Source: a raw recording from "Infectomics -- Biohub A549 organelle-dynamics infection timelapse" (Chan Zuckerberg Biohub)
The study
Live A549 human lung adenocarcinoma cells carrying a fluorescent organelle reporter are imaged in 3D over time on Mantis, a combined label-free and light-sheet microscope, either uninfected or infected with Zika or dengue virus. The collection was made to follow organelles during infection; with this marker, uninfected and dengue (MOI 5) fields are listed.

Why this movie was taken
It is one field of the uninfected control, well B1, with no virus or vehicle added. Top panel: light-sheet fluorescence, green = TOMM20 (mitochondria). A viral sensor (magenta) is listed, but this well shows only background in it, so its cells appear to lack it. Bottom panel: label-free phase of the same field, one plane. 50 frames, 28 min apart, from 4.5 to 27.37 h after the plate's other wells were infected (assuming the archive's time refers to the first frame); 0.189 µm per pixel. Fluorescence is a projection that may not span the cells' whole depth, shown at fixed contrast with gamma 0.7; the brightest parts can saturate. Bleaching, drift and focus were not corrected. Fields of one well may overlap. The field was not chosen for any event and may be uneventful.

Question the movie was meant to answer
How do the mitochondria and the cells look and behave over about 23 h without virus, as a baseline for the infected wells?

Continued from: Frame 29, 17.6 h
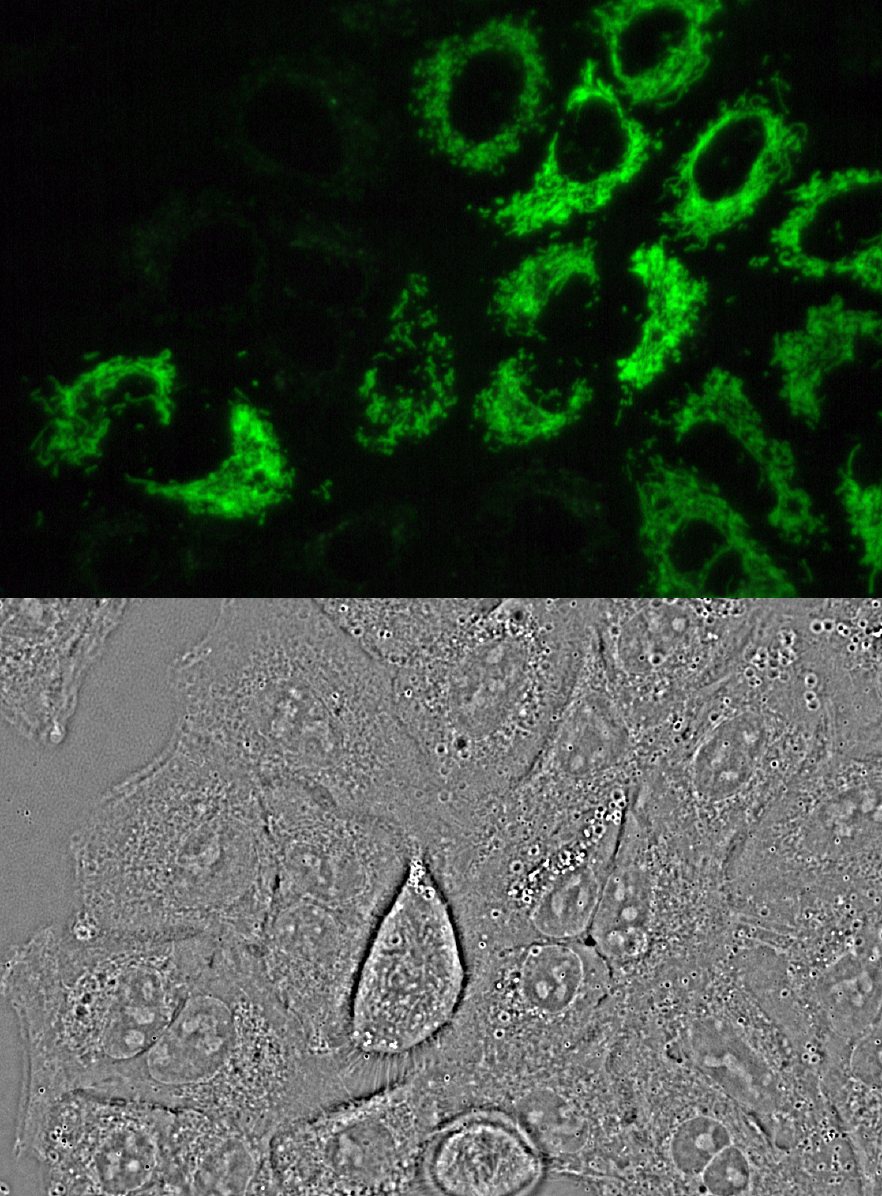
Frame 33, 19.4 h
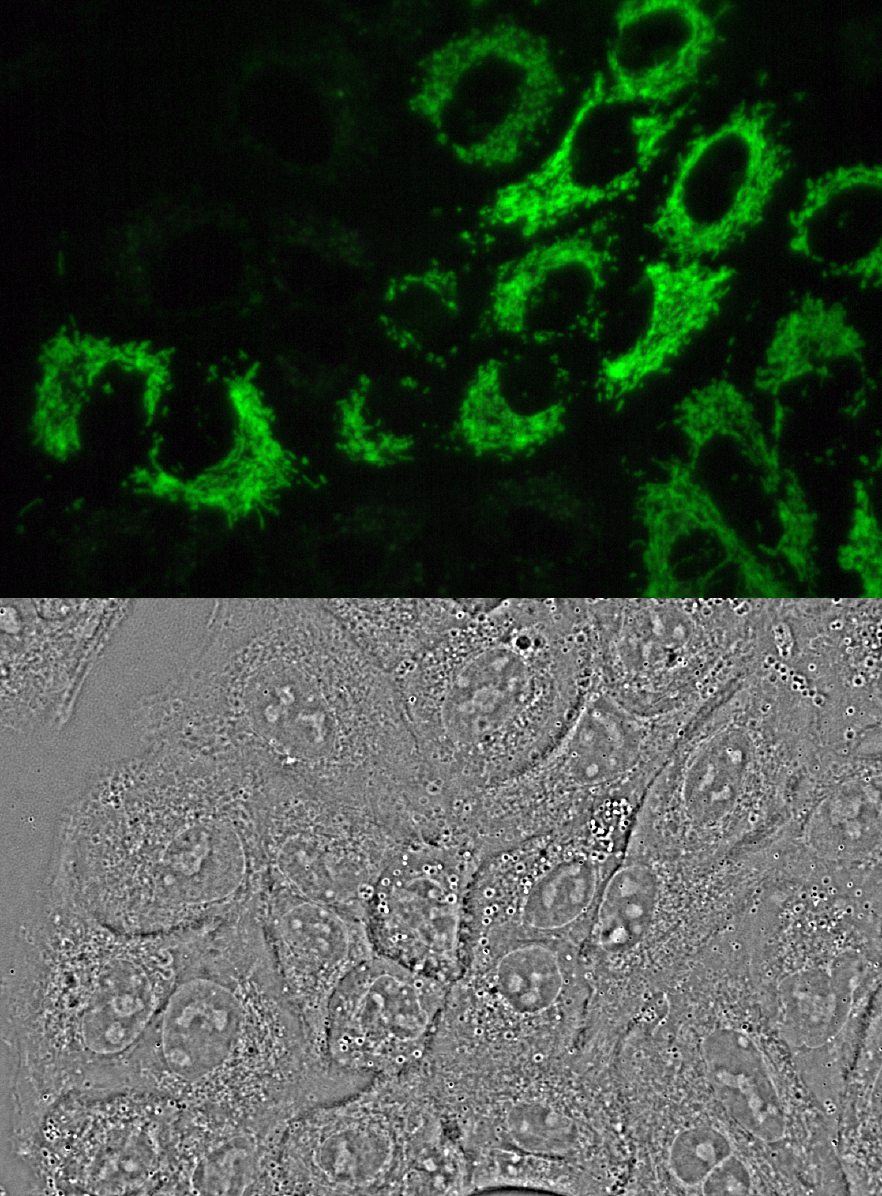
The teardrop-shaped cell completes division, confirming mitosis, but its daughters leave it at different speeds. It is round at 18.0 h, with short mitochondria scattered through it, and two blebbing lobes by 18.5 h. Both daughters have nuclear outlines by 19.0 h. By 19.4 h the lower one has flattened, while the upper still has a compact, thick-edged outline, so re-spreading lags behind nuclear re-formation.

Both daughters inherited mitochondria, which form a partial ring in each lobe at 18.5 h. The lower daughter then gathers them into a crescent away from its sister, while the upper keeps a sparse ring of short pieces. Their network has not yet regained long tubules nearly an hour after separation, so recovery by fusion varies more than the earlier one-frame example suggested. The lower daughter gives about 1.4 times the upper's TOMM20 signal at 18.5 h. That may reflect unequal sharing, but the upper is still thick and the projection could miss part of it.

The rounded dark cell at the lower margin also divides: it is two lobes with a furrow by 18.0 h, and both daughters have flattened with nuclei by 19.4 h. Elsewhere, crescents persist in the earlier daughters and their bright neighbour, and the binucleate cell remains in interphase.

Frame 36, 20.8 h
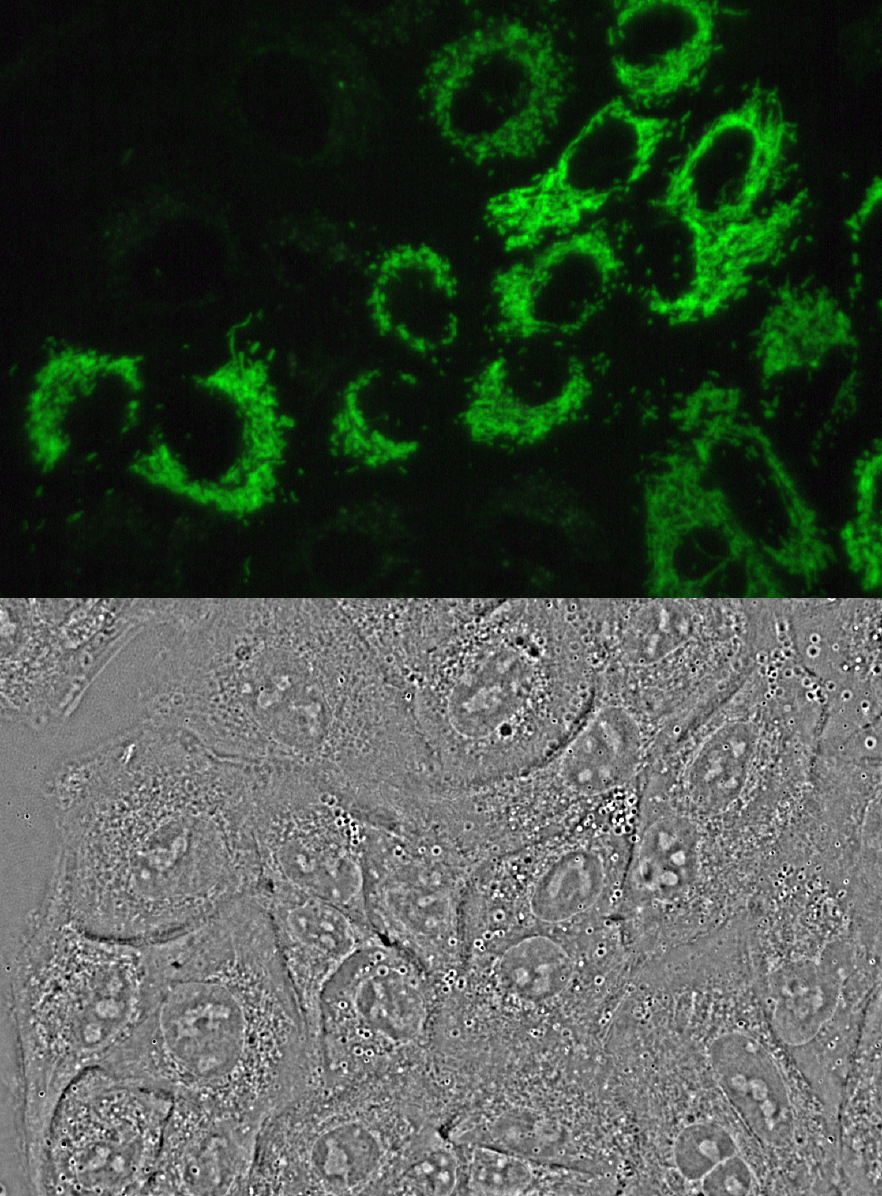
No new mitosis is visible; the latest daughters are finishing re-spreading and rebuilding interphase mitochondrial layouts. The upper daughter kept a compact outline with thick, dark edges until 19.9 h and flattened clearly only by 20.4 h, almost three hours after its mother rounded. Its sparse ring has become denser and nearly closed, although many pieces remain short. As it flattens, its total TOMM20 signal rises to match its sister's, so the two probably inherited similar shares. Much of the apparent thickening would then be mitochondria settling into the imaged depth, with inward transport or fusion possibly adding to it. The sister keeps a crescent, so the two organise their inherited mitochondria differently.

The central bright cell's nucleus moves away from the neighbouring daughter's. Meanwhile its mitochondria extend partway back around the nucleus, and the daughter's open arc closes into a sparse ring. This supports nuclear crowding as one influence on the crescents, though centrosome movement could do the same. The central mass now borders the elongated cell's ring, but apparent contact in projection does not show mitochondrial exchange.

The binucleate cell remains in interphase.

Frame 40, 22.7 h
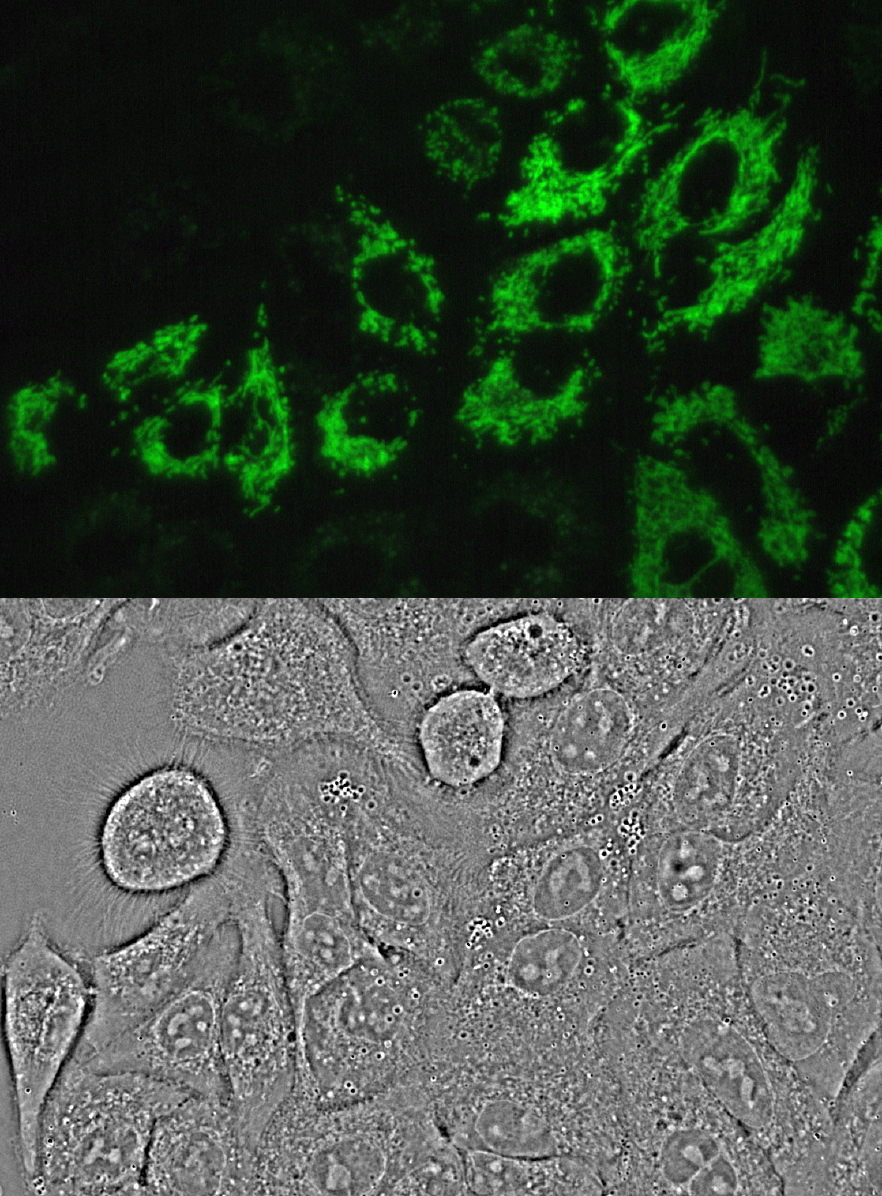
A burst of mitosis sweeps the island's left and upper parts. In the lower-left pair, the right cell draws in its edges at 21.3 h and is two blebbing lobes by 21.8 h, when its flat partner has rounded. The partner has split by 22.2 h, and most of the four daughters are flattening, with nuclei visible, by 22.7 h. The dimmer upper cell, still flat at 21.8 h, rounds at 22.2 h and is now two compact daughters, each inheriting short mitochondria. At the free margin, a nearly dark cell has just rounded, probably entering mitosis; long retraction fibres cross the substrate it uncovered. The near-synchrony could reflect shared ancestry or chance.

These divisions reopen gaps in the sheet, so bare substrate does not by itself mean cell loss. Meanwhile interphase neighbours keep remodelling: one upper-right cell's crescent straightens into a band beside its nucleus, while the central cell's open arc becomes a nearly closed ring. The binucleate cell still has not divided.

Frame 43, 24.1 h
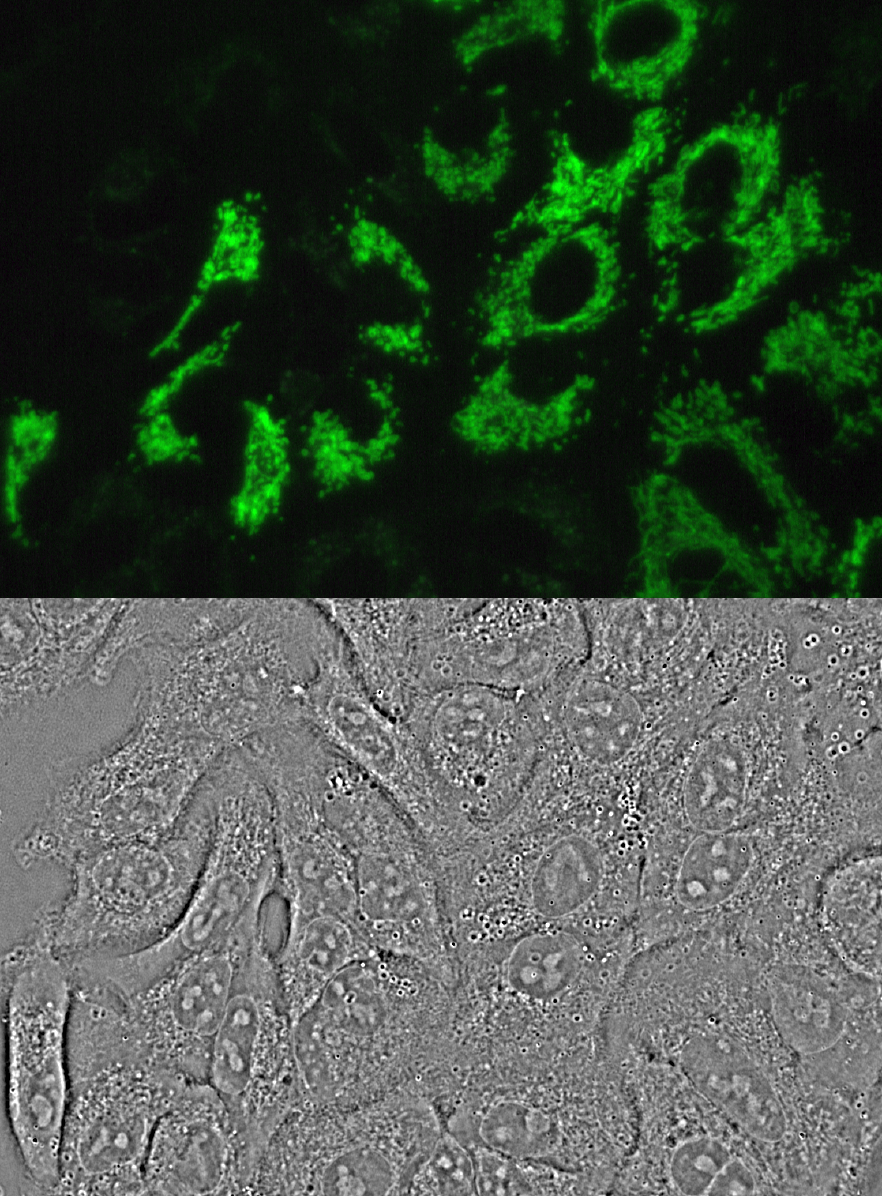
The division burst continues, and its daughters quickly reclaim the bare substrate. The rounded margin cell was indeed mitotic: it is two lobes by 23.2 h. The nearly dark cell above it was still flat at 22.7 h, but its nuclear outline and nucleoli, clear at 22.2 h, had already gone. It is two rounded lobes by 23.2 h, so mitotic entry came before rounding here and the rounded stage fell between frames. Both pairs are flattening by 23.6 h and have clear nuclei and nucleoli by 24.1 h, with one daughter elongated between its neighbours. Re-spreading, probably actin-driven, shrinks the gap at the free margin, supporting rounding rather than cell loss as its cause. A rounded cell newly visible at the far right edge may be entering mitosis.

In the recent lower-left daughters, mitochondria polarise as the cells elongate: one gathers a mass at one end of its nucleus with a tail alongside, and another forms an arc. Many remain short pieces. The teardrop cell's upper daughter, now in interphase, opens its ring into two clusters, again reversing an earlier closure. The binucleate cell remains in interphase.

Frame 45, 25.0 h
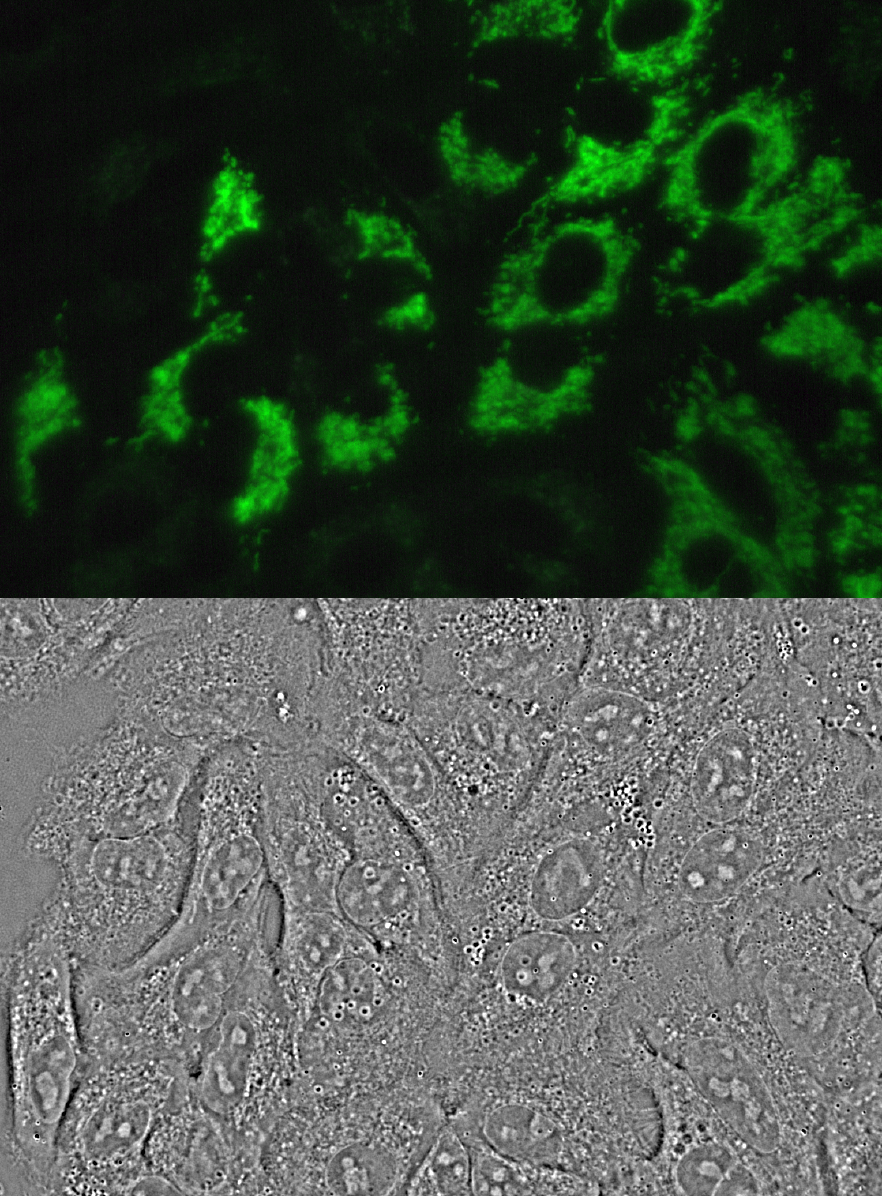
Division gives way to re-spreading in most of the island, and no new mitotic rounding is evident. The daughter elongated between its neighbours at 24.1 h flattens by 24.6 h and its narrow nucleus becomes broader, probably as its adhesions re-form and its cortex relaxes. The outer lower-left daughter lags: it is still narrow and thick-edged, although its mitochondria broaden into a wider patch at one end of the cell. A small gap between the upper lower-left daughter and its nearly dark neighbours narrows to a slit. The rounded cell at the far right seems to have split, but it lies too near the field's edge to be sure.

The mitochondrial tail in the upper lower-left daughter breaks up and shortens as its main mass stays polarised, so this layout is also changeable, probably through transport or fission. In contrast, a neighbour of the central ringed cell now shows a thin tubule reaching outward. The smoother networks elsewhere at 25.0 h may be slight defocus, so they do not demonstrate fusion. The binucleate cell remains in interphase.

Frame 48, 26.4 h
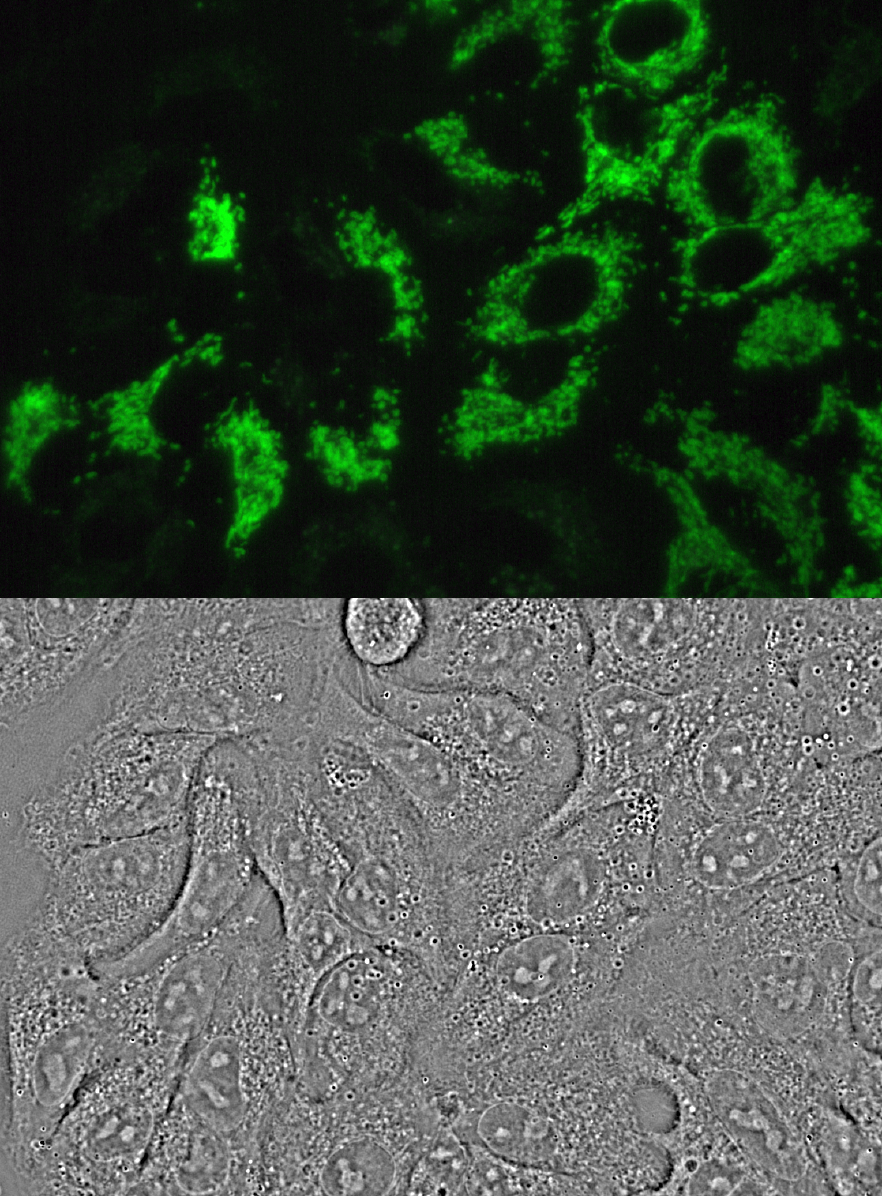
Mitosis continues at the field's edges while the recent daughters finish spreading. At the lower right, a labelled cell partly outside the field is two rounded lobes with short mitochondrial pieces at 25.5 h, and has flattened by 26.0 h. A nearly dark cell at the island's upper edge is flat at 25.5 h, draws in on retraction fibres by 26.0 h and is a compact sphere at 26.4 h. This matches earlier mitotic entries, but its division is not yet visible. At the left margin, the narrow, thick-edged daughter flattens and its nucleus broadens. The slit beside the upper lower-left daughter does not close: it widens at 25.5 h and narrows again, so its borders advance and retreat.

Short, separate mitochondria are distinct again from 25.5 h, so the smoothness at 25.0 h was mainly defocus rather than fusion. The interphase cell with two clusters joins them into one band along its nucleus, and an open arc in a right-hand cell closes into a ring. In contrast, the upper lower-left daughter loses most of its tail and keeps a compact mass. Transport and nuclear movement could explain these shifts, again without virus.

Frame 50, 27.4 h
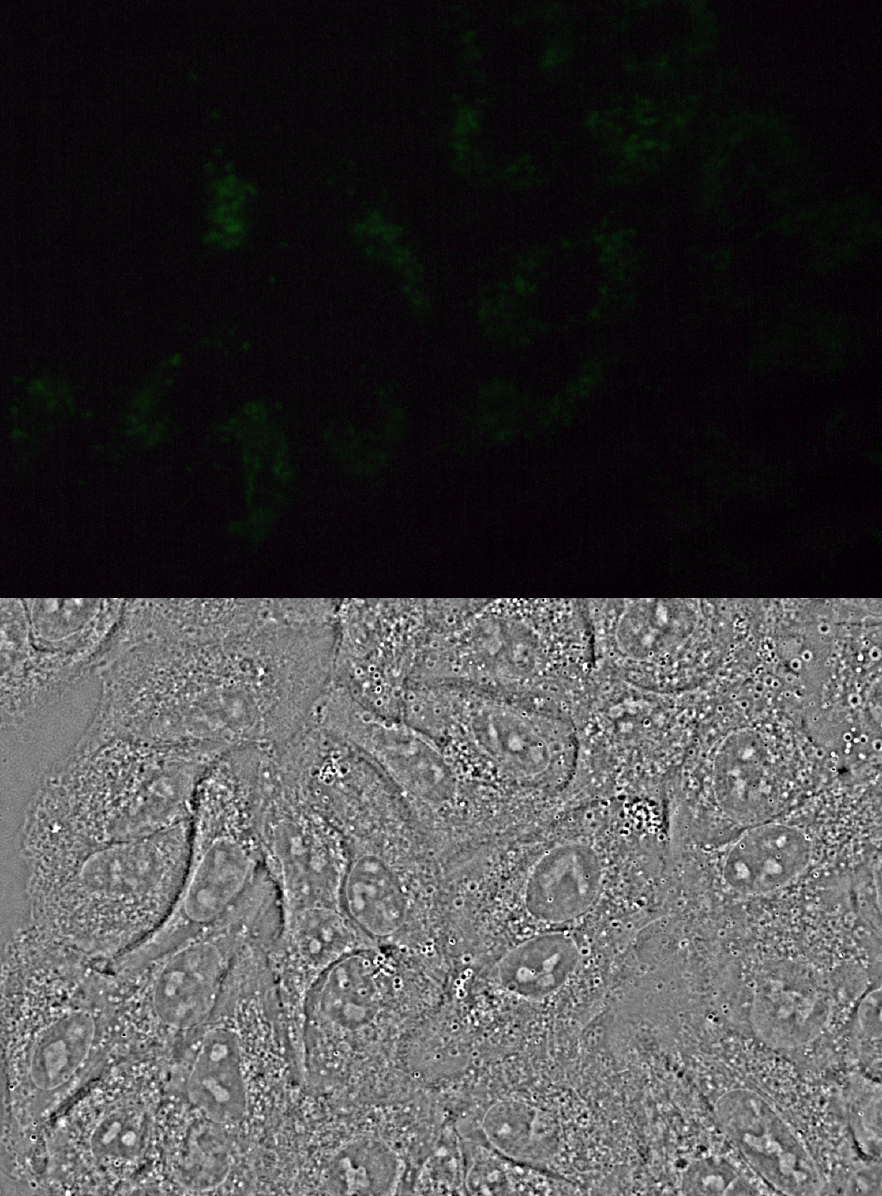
The cells stay alive and adherent to the end, so the abrupt loss of TOMM20 signal at 27.4 h is almost certainly an imaging failure. It dims every cell within one 28-min step, while the phase still shows spread cells, intact nuclei and clear nucleoli, and the faint residue keeps the same crescents and rings. Mitophagy or reporter shutdown should take longer and vary between cells, so this frame cannot serve as a mitochondrial baseline.

The rounded cell at the upper edge has flattened by 26.9 h into a granular, vesicle-containing cell. That fits mitotic exit, with a sister perhaps out of view, but no cleavage was seen. At 26.9 h mitochondria still shift: in an upper-right cell, tubules extend across the nuclear area of a ring, while a neighbour draws its tail into a broader mass. A smooth round area in the lower sheet, possibly a closing gap or a vacuole, disappears by 27.4 h. Without virus, then, this island keeps dividing, re-spreading and reversibly repositioning its mitochondria.

